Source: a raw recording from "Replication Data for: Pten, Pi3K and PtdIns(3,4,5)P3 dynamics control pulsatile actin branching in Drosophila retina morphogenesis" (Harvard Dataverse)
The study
The authors film live Drosophila retinas (pupal, inferred; exact age not recorded) by confocal microscopy and compare wild-type eyes with eyes altered in Pten, Pi3K or Rac, using reporters of junctions, actin, myosin II and signalling molecules. Pi3K makes the lipid PIP3; Pten removes it.

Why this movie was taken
It is one of several recordings of the PIP3 sensor, collected to compare genotypes; this eye is wild type. Green: tGPH, a GFP-tagged PH domain that reports PIP3. Magenta: Shotgun::Cherry (E-cadherin, cell junctions). Overlap is white. The view is face-on; per general knowledge, each ommatidium has four cone cells inside two primary pigment cells, surrounded by lattice cells and bristles. Single panel, 60 frames 60.1 s apart, 0 to 59.1 min, 0.178 µm per pixel; no stimulus recorded. Stacks were z-aligned, Gaussian-smoothed, projected and drift-corrected, so black margins are padding and depth is lost. Contrast is fixed per channel. The eye is curved and the slab thin: dark edges, changing visible area or fading can reflect focus drift or bleaching, and sudden whole-field jumps are probably stage, focus or animal movement.

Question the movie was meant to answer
Where is the PIP3 sensor found in wild-type retinal cells, and does its level at cell contacts change over about an hour?

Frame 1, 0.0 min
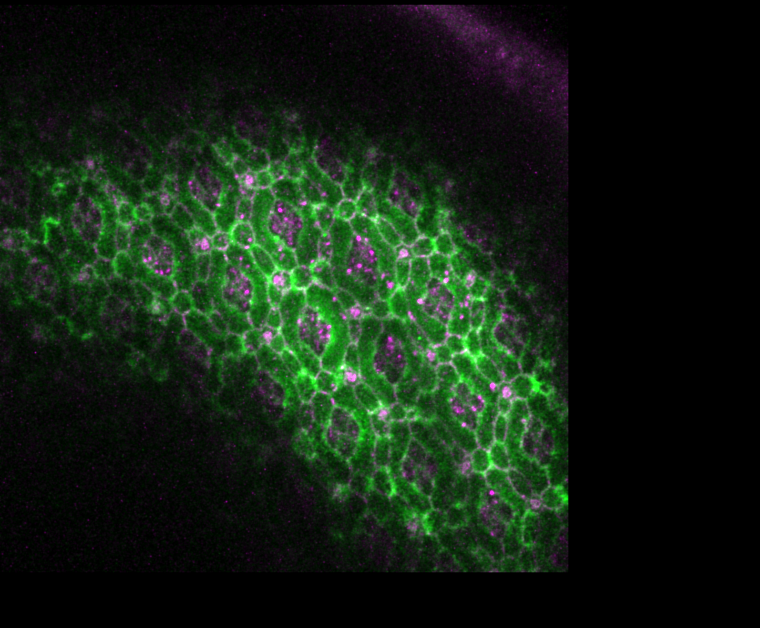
The fly retina is a single epithelial sheet tiled with ommatidia, whose cells hold together through E-cadherin junctions while actomyosin tension and actin-driven protrusion reshape their contacts. PI3K makes PIP3 at the plasma membrane and Pten removes it. In other cells PIP3 often promotes Rac and branched actin, so it could help contacts expand. tGPH binds PIP3 from a cytoplasmic pool, so its enrichment at membranes over cytoplasm reports the balance between the two enzymes. This wild-type eye sets the baseline for whether that balance shifts over an hour.

The ommatidial pattern is already recognisable: two crescent-shaped primary pigment cells enclose each cone-cell group, and smaller lattice cells and compact, E-cadherin-rich bristle groups fill the spaces between, so the eye is probably past early cell sorting. The lattice cells carry tGPH along their outlines, largely overlapping E-cadherin, but unevenly: some contacts and corners are much stronger than others, suggesting local differences in PIP3, although two apposed or tilted membranes also add signal. The primary cells hold much diffuse tGPH, probably unbound sensor. The cone cells show little tGPH but many E-cadherin puncta, possibly trafficking vesicles. Dimming toward the flanks follows the eye's curvature, so it says nothing about PIP3 there.

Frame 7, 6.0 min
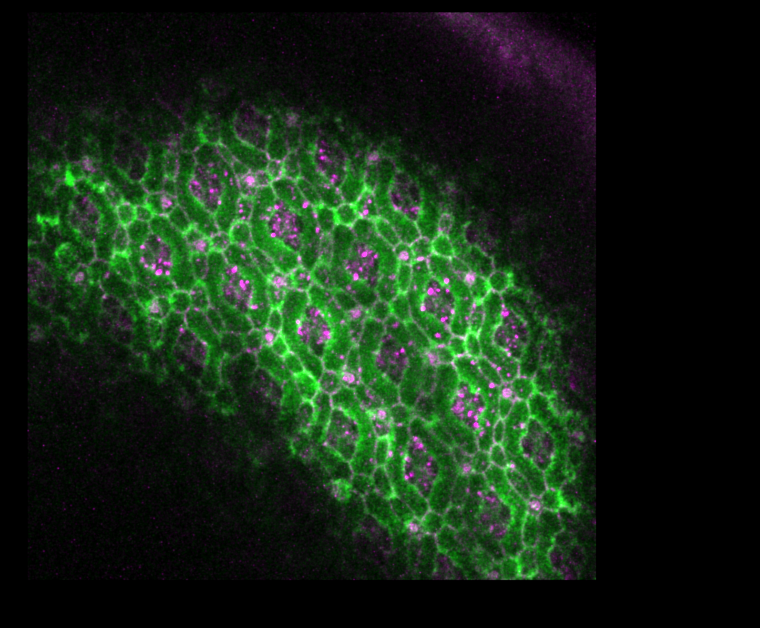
The lattice keeps its architecture and its overall PIP3 pattern over these six minutes: the ommatidia I can follow retain their primary cells and bristle groups, and no neighbour exchange is clear. tGPH still outlines the lattice cells. One cluster of small lattice cells keeps strongly marked contacts, while some contacts beside other bristle groups are weaker than at the start. PH-domain sensors generally exchange on and off membranes within seconds, so a patch lasting minutes probably reflects continuing PI3K synthesis balanced against Pten removal, or a stable overlap of membranes, rather than trapped sensor. The weaker contacts could be local PIP3 fluctuations, but they do not yet form a trend.

The cone-cell E-cadherin puncta rearrange from minute to minute, which fits mobile vesicles better than fixed junctions, though small depth shifts could contribute. More ommatidia along the flanks have come into view, so their apparent gains in sensor and puncta probably reflect a changed focal plane.

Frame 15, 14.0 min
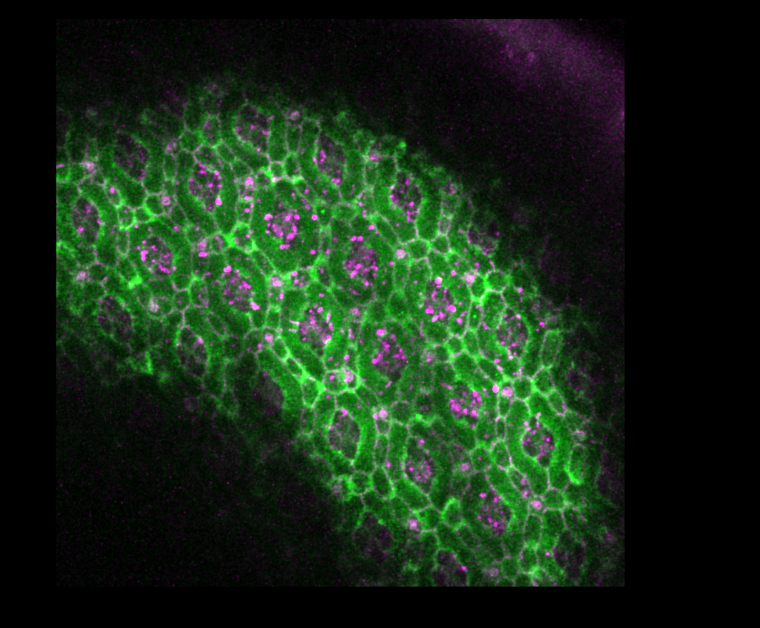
The lattice cells redistribute PIP3 among contacts while keeping their arrangement. tGPH is now weaker at some contacts that were strong at 6 min, while a compact patch beside one ommatidium appears by 13 min and persists at 14; another, between lattice cells, is prominent only at 14. Because these patches are confined to single contacts or corners while nearby outlines stay modest, local shifts in the PI3K-Pten balance are plausible, though membrane folding or tilt could also concentrate the sensor. In other studies, retinal lattice contacts cycle between actomyosin contraction and actin-driven expansion; brief PIP3 rises could belong to the expanding phase, but I cannot match these patches to a length change here.

Primary cells keep their diffuse sensor. Cone-cell E-cadherin puncta keep rearranging, and some look like short streaks, probably vesicles moving during the stack. Clearer flank ommatidia again reflect focus, so there is no tissue-wide PIP3 trend yet.

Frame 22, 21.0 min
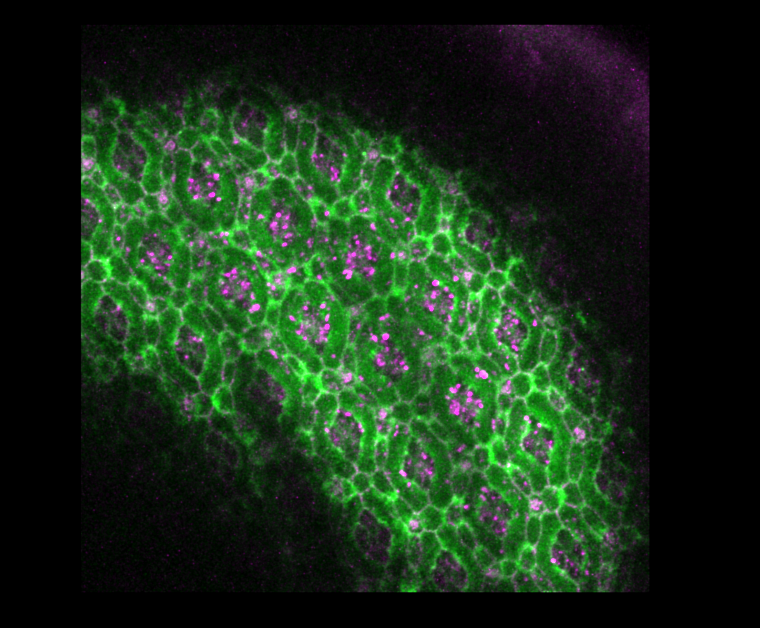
The lattice cells keep turning over PIP3 contact by contact, without a tissue-wide rise or fall. The compact tGPH patch seen beside one ommatidium at 13 to 14 min is still compact at 15, then draws out along its contact from 16 to 18 and comes close to ordinary only by about 21. This enrichment therefore decays over several minutes rather than switching off, while neighbouring contacts stay outlined. A corner between bristle-group lattice cells on the right flank, strong at the start of the movie and again at 10 to 12 min, is also marked from 16 to 19. Such independent timing fits local PI3K synthesis and Pten removal falling in and out of balance, although membrane tilt could produce some of it. I see no clear neighbour exchange.

By 20 to 21 min one primary cell pair shows stronger tGPH where it borders its cone cells, perhaps local PIP3 or a more favourable view of that membrane. E-cadherin puncta keep rearranging, and many now lie outside the cone cells, in the primary and lattice cells. At the crown of the eye, lattice outlines blur by 21 min in both tGPH and E-cadherin, so focus explains that loss better than falling PIP3.

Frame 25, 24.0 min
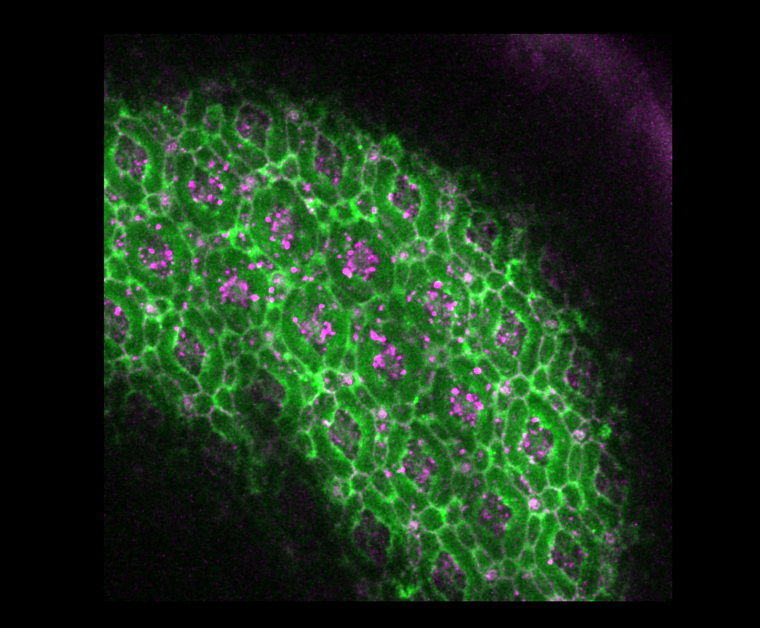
Lattice cells concentrate PIP3 at another pair of corners while the tissue-wide pattern holds. In the lattice between two neighbouring ommatidia near the crown, tGPH is modest at 21 min and gathers into compact patches at 22 to 23. By 24 the patches have partly thinned into the outline of a small lattice cell, but its corners stay clearly enriched, so the burst is not over. A local rise in PI3K activity, only partly offset by Pten, is plausible. The rise comes while the focal slab lies deepest at the crown, so a small cell's tilting membrane could look similar, and I cannot link the patch to a contact changing length. Strong contacts elsewhere persist, so PIP3 is not pulsing in unison.

The primary cell pair noted at 20 to 21 min still shows enriched tGPH facing its cone cells at 24, which makes a one-frame fluctuation unlikely, though a steady favourable tilt remains possible. E-cadherin puncta keep rearranging in cone cells and outside them, without a matching tGPH change.

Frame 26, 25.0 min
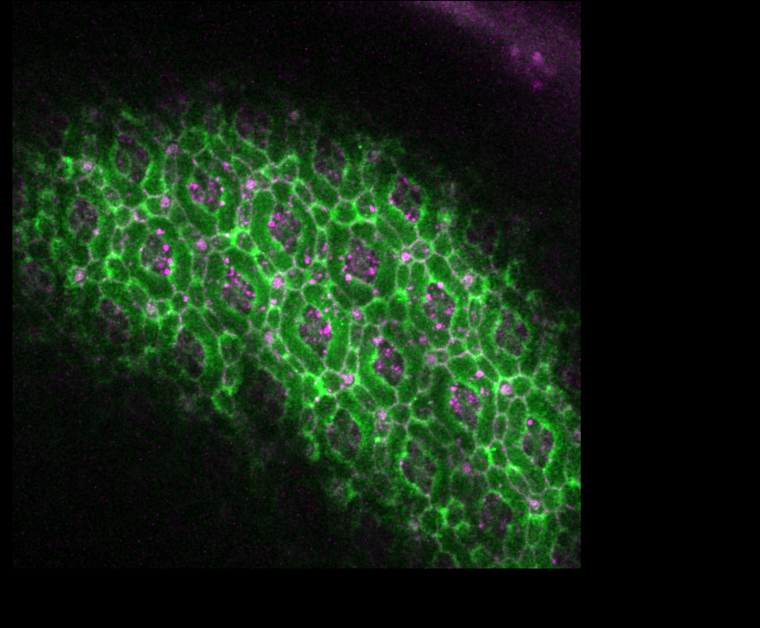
The cells have not remodelled in this minute. The whole eye shifted within the imaged field and the focal slab moved, so we are now sampling the same cells at a different depth. Crown lattice cells regain crisp E-cadherin and tGPH outlines while the flanks dim. On a domed eye, that fits a slab moved apically, back to the crown's junctions, and confirms that the earlier blurring there was not PIP3 loss.

Crown cone cells show fewer large E-cadherin puncta at this level, so many probably sit below the junctions, as trafficking vesicles would; nothing suggests they were suddenly consumed. Crown primary cells now look like sharper crescents bordering their cone cells, so the tGPH edge noted at 20 to 24 min may depend partly on depth.

One tGPH-rich lattice corner between crown ommatidia stays strong across the shift, making genuine PIP3 enrichment there somewhat more likely, although apposed membranes could still contribute. Levels before and after this jump should not be compared directly.

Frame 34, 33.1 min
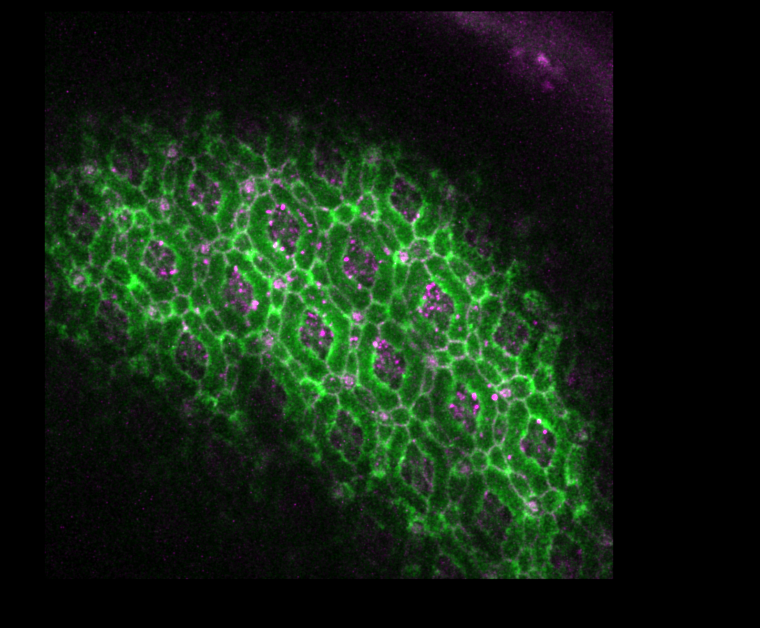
The lattice cells switch PIP3 enrichment on again at corners that have carried it before, while holding their arrangement; I see no clear neighbour exchange. The strong tGPH corner between two crown ommatidia from 25 min weakens to ordinary outlines by 28 to 29. A compact patch re-forms in the same stretch by 30, remains to 32 and spreads into thinner contacts at 33. A second corner, beside a neighbouring ommatidium on the flank, is the one that lit at 12 to 18 min; it brightens from 30 and is compact at 32 to 33. A third, beside the right-flank bristle group, is plain from 25 to 29 and refills by 32 to 33. Some corners therefore look like recurrent sites of PI3K activity countered by Pten, rather than permanently thick membrane overlaps, although repeated tilting is possible. They do not rise as part of a tissue-wide trend.

Cone-cell E-cadherin puncta keep regrouping. At the present, more apical depth large puncta stay at roughly the reduced level reached at 25 min, which supports my earlier suggestion that many lie below the junctions. Duller flank cells follow the focal plane, so I would not read PIP3 loss there.

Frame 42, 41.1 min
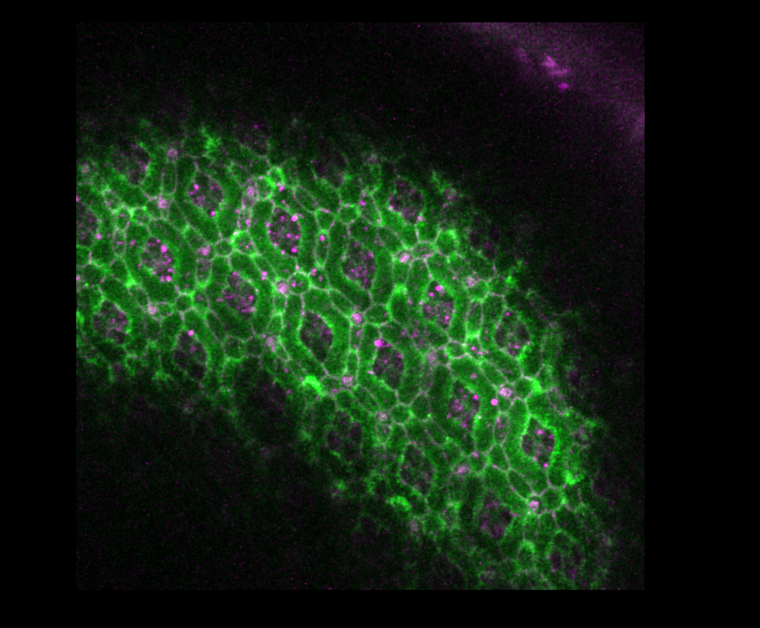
The lattice cells hold PIP3 enrichment for very different times at different contacts. A compact tGPH patch at the lower crown margin strengthens from 34 to 41 min, and the recurrent flank corner lit since 32 also stays compact to 41, so PI3K input there may be sustained. A contact beside a crown bristle group fills with tGPH from 33 to 38 and fades over 39 to 40. Its patch is about 1 µm thick while E-cadherin there stays thin and patchy, so a sheet of PIP3-rich membrane, perhaps a protrusion, fits better than two membranes seen edge-on. That contact looks longest, near 3.5 µm, while the patch is bright and nearer 2 µm afterwards: one tentative hint that PIP3 accompanies expansion.

A corner on the upper flank lights strongly at 35 and declines by 41, small lattice cells beside another bristle group gain tGPH from 38, and the right-flank corner goes dark at 37 to 39 and is lit again by 41. These sites are regulated locally, and I see no neighbour exchange.

E-cadherin puncta become fewer by 41 min while the visible cap of the eye shrinks, so the drifting focal plane probably explains much of the fall. The tGPH in primary cells remains mostly diffuse.

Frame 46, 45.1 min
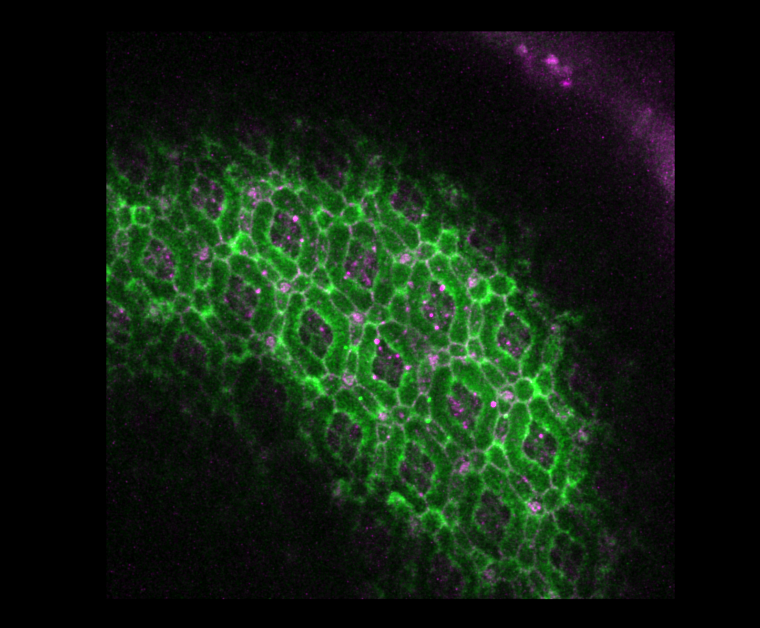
The lattice cells dim one long-lived PIP3 enrichment without ending it, while others build. The compact tGPH patch at the lower crown margin thins to streaks from 42 to 44 min and is thickening again by 45, so it fluctuates at a standing site, which makes a fixed membrane fold less likely. The corner beside the right-flank bristle group, dark at 38, is compact and broad throughout 41 to 45, filling the angle between three cells while E-cadherin marks only thin outlines. The small lattice cells beside a crown bristle group, marked since 39, peak at 43 to 44 and drop by 45, just as a corner between two crown ommatidia gathers a patch from 43 that persists. A corner beside another bristle group fades between 42 and 45, and a small flank cell gains a tGPH outline from 43. These opposing changes favour local PI3K-Pten control over a shared rhythm; I see no clear neighbour exchange. The recurrent flank corner also fades by 45, but that flank dims in both channels, so focus probably contributes.

Tiny tGPH dots are more noticeable among the lower crown cells by 45, possibly vesicles, but their origin is unclear. E-cadherin puncta are again fewer, in step with the shrinking field of cells in focus.

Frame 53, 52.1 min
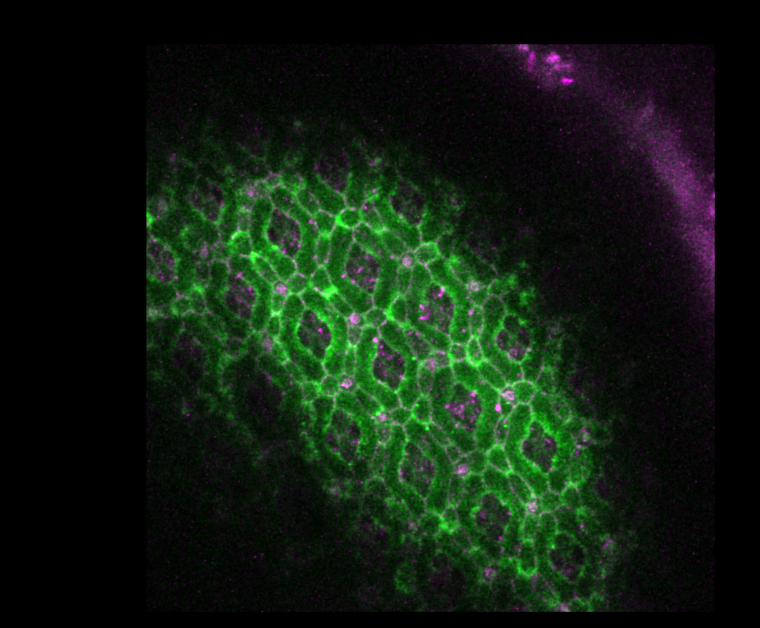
The lattice cells hand PIP3 enrichment from one contact to another while their arrangement stays the same, with no clear neighbour exchange. A short contact where three crown ommatidia approach each other is already bright at one end at 45 min, spreads into a larger compact patch by 49 to 50 and remains strong at 52. The lower crown margin patch that thinned at 42 to 44 recovers fully from 46 to 49, then returns to ordinary outlines by 51. The broad patch beside the right-flank bristle group lasts to 47, shrinks at 48 and is gone by 49. A corner between two crown ommatidia weakens around 46 to 47 and recovers at 48 to 50, and another, between upper crown ommatidia, fills at 52. Repeated local PI3K input, cleared by Pten, would explain sites that light up independently and recur, though membrane tilt remains possible and I have not matched these patches to a length change.

One crown primary cell pair keeps stronger tGPH along its cone-cell border, as others did earlier, so this border may carry PIP3 too. Tiny tGPH dots are still present at 52. The left flank dims in both channels as the eye drifts, and contact and cytoplasmic signal fall together, so there is still no tissue-wide PIP3 trend.

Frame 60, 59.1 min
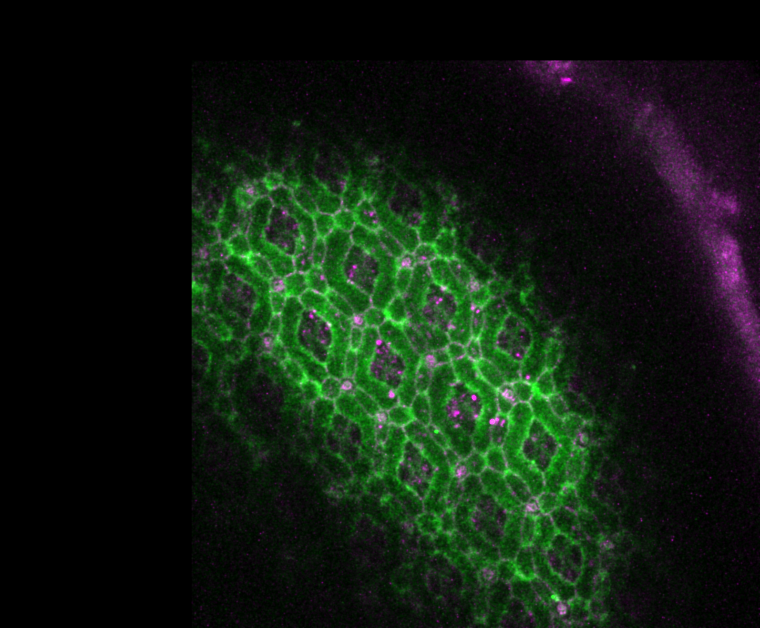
The lattice cells finish the hour still shifting PIP3 enrichment between contacts, with no clear neighbour exchange. Between upper crown ommatidia, tGPH fills one side of a small lattice cell as a crescent over 1 µm wide from 52 to 56 min and fades by 58, while E-cadherin there remains a thin outline. That breadth suggests a sheet of PIP3-rich membrane, perhaps a protrusion, though membrane lying flat in the slab could look the same. The three-ommatidia contact that was strong at 52 returns to ordinary outlines by 58 to 59. Beside the right-flank bristle group, tGPH starts as a dot at 55 and is a compact patch by 57 to 59, at the same corner that was lit at 0 to 4, 10 to 12, 32 to 35 and 40 to 47 min. The lower crown margin also relights at 57 to 58. Return to the same corners makes locally recurring PI3K output, cleared by Pten, more likely than chance tilting.

A large E-cadherin punctum beside that bristle group, outside the cone cells, has been visible in most frames since the start and is joined by others by 58 to 59, so these probable vesicles are not exclusive to cone cells.

Over the hour, the PIP3 sensor concentrates at lattice contacts and some primary-cone borders, primary cells also hold a diffuse pool, and cone-cell signal stays low. Individual contacts fluctuate over minutes, while the average membrane-to-cytoplasm ratio in the crown stays near 1.6.

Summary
The retinal epithelium holds its ommatidial lattice together through E-cadherin junctions, while PI3K makes PIP3 at membranes and Pten removes it. tGPH moves between cytoplasm and membrane, so its local enrichment suggests where synthesis outpaces removal. Throughout the hour, lattice cells carry tGPH unevenly along their contacts, primary pigment cells hold mainly diffuse sensor, and cone cells show little.

The lattice cells keep their arrangement, with no clear neighbour exchange, but enrichment moves among contacts and often returns to the same ones. A corner beside the right-flank bristle group is bright at 0 to 4, 10 to 12, 32 to 35, 40 to 47 and 55 to 59 min. A flank corner lights at 12 to 18 and again from 32 to 43. A lower crown margin patch thins at 42 to 44, recovers to 49, is ordinary by 51 and relights at 57 to 58. Recurring local PI3K-Pten imbalance probably explains these changes. The jump at 25 min and changing flank visibility reflect movement and focus, not PIP3 signalling.

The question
The movie answers partly. Location is fairly clear: lattice-cell contacts carry the most consistent tGPH enrichment, largely overlapping E-cadherin, while primary cells hold diffuse sensor with some enrichment facing cone cells (0, 25, 45 and 59 min). Cone cells show little. Individual contacts rise and fall over minutes, up to about 1.5-fold relative to their surroundings, but the crown average does not change: membrane tGPH stays 1.64 ± 0.03 times cytoplasmic tGPH, 1.65 at the start and 1.63 at the end. Raw tGPH in the crown drops by about a quarter between 24 and 59 min, alongside E-cadherin, as expected from focus or bleaching. True PIP3 change at a contact is not proven, because membrane tilt and overlap also alter tGPH. The link to contact length is unresolved: across about 180 contact traces, tGPH tended to be high before lengthening, but E-cadherin did the same, so geometry may explain it. Differences from Pten, Pi3K or Rac eyes are not shown here.

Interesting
1. The same lattice corners relight, independently of one another and for minutes at a time, and some patches are over 1 µm wide while E-cadherin stays thin. They may be repeated PIP3-driven protrusions; in pupal eyes lattice contacts are known to alternate contraction with growth (PMC12848579). Moderate confidence in the recurrence, low in its cause. Test: track tGPH against a neutral membrane marker, contact length and branched actin, with acute PI3K inhibition.

2. E-cadherin puncta are many in cone cells and also occur in primary and lattice cells. In the crown, large puncta increase from about 95 to 170 by 24 min, drop to 110 in the one-minute focus jump and reach about 50 by the end, so their number mostly follows depth, with many probably below the junctions. Moderate confidence that they are endocytic or recycling vesicles; no evidence that their load changed. Test: full-depth stacks with Rab5, Rab7 and Rab11 markers, or blocked endocytosis.

3. Primary cells sometimes enrich tGPH facing cone cells (20 to 24 and 52 min), while cone cells stay dim. In a pten mutant eye from the same dataset the cone cells are clearly outlined, so wild-type cone cells may be dim because Pten keeps their PIP3 low rather than because they lack sensor, though age and depth may differ. Low confidence. Test: mosaic Pten loss in single cone cells, beside a PIP3-blind PH mutant.

